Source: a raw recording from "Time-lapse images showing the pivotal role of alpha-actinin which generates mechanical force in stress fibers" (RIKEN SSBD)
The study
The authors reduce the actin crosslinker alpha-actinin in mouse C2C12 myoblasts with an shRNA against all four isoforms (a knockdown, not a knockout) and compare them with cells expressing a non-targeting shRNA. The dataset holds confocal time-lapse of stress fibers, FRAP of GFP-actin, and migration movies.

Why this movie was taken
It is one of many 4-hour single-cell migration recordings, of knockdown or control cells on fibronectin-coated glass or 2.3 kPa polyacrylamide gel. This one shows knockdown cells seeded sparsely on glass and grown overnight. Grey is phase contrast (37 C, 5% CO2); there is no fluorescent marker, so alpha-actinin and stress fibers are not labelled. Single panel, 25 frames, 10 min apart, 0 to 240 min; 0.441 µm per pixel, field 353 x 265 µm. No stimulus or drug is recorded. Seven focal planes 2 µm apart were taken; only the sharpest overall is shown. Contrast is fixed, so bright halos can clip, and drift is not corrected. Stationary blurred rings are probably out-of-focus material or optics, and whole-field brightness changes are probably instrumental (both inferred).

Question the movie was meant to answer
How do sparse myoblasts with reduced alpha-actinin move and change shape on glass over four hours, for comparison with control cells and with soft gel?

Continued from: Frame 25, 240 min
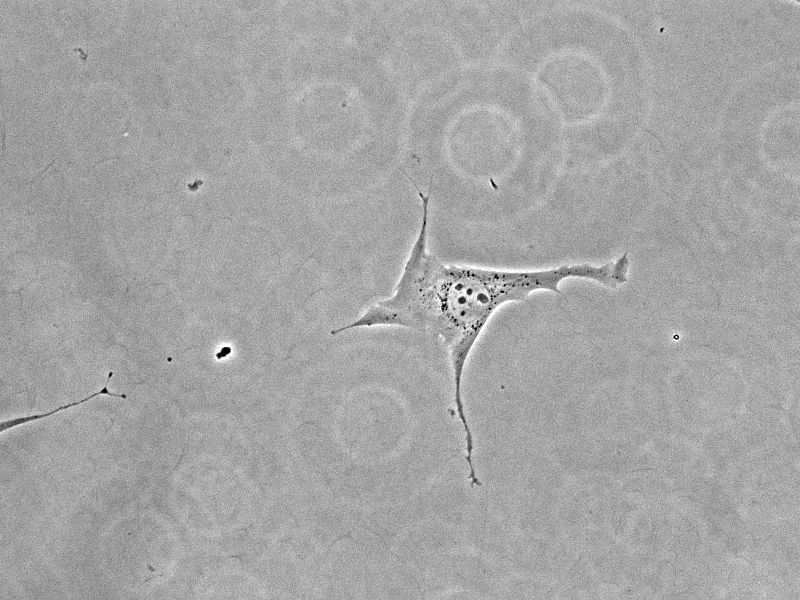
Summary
The myoblast pushes out membrane, probably by actin assembly, holds the glass at a few arm tips, and travels only when one pull wins. From 0 to 130 min it extended, drained and refilled four competing arms while its nucleus crept about 8 µm toward the fan-tipped arm by 100 min, then gave part of this back. Its long tapered arm withdrew about 20 µm at 60–90 min with little body advance. Around 140–160 min the nucleus shifted about 5 µm sideways, probably as tension between arms changed. From 160 min one protrusion dominated, and by 240 min the nucleus had moved about 18 µm toward it, with granules entering the front arm. The lower arm also lengthened, and the tapered arm kept its hold. Over four hours the nucleus moved roughly 24 µm net, while the front tip advanced about 53 µm and the tapered tip drew in about 24 µm, so the cell both moved and stretched. The concave edges fit continuing contractility, but actin, myosin and adhesions were not visible.

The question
The movie answers this partly. It describes one knockdown cell well: multipolar, with unstable fans and branches until about 130 min (0, 60 and 100 min frames), then slow directed movement. Average net nuclear speed was about 6 µm/h, rising to about 13 µm/h after 160 min (160 and 240 min frames). Several arms remained attached, so polarization did not bring full rear release. The other cell is cut off by the field edge and shows only process dynamics. In two control movies on glass, five nuclei moved roughly 5–53 µm net in the same time, a range that includes this cell. Control cells, though generally broader or more elongated, also made short-lived fans, beaded threads and retained tips. Those features alone therefore cannot be blamed on reduced alpha-actinin. So few cells cannot settle whether it changes speed or detachment, and soft gel was not compared. The knockdown level in this cell is also unknown.

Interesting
1. The nucleus turned about 290° net clockwise, with a brief reversal of about 25° at 120–150 min, and most of this came while it barely travelled. The nucleolar pattern stayed trackable although two nucleoli apparently merged near 130 min. Unbalanced dynein or actin forces could drive the turning. I am confident of the rotation; its cause is a guess. Three control nuclei, in broader or elongated cells, turned only about 10–45°, too few to blame the knockdown. Track labelled chromatin in control and knockdown cells of matched shape, then inhibit dynein or disrupt LINC complexes.

2. Swellings moved out along the lower arm at 0–20, 130–160 and 170–210 min, the first and last opening a fan at its tip. The last covered about 37 µm in 30 min, roughly 1.2 µm/min, slower than the 2–3 µm/min of neuronal actin waves [PMC5741660]. They could be actin waves or cytoplasm squeezed outward. The sequence is fairly clear, though 10-min sampling could link separate beads; the mechanism is a guess. Compare LifeAct with a soluble volume marker, and inhibit myosin II.

3. Arms drained to beaded threads and some refilled, notably the upper arm, the front fingers and the end of the tapered arm. Lasting adhesions may preserve routes for renewed protrusion. I am moderately sure of refilling but not of adhesion. Image paxillin and a membrane marker, and cut threads by laser.

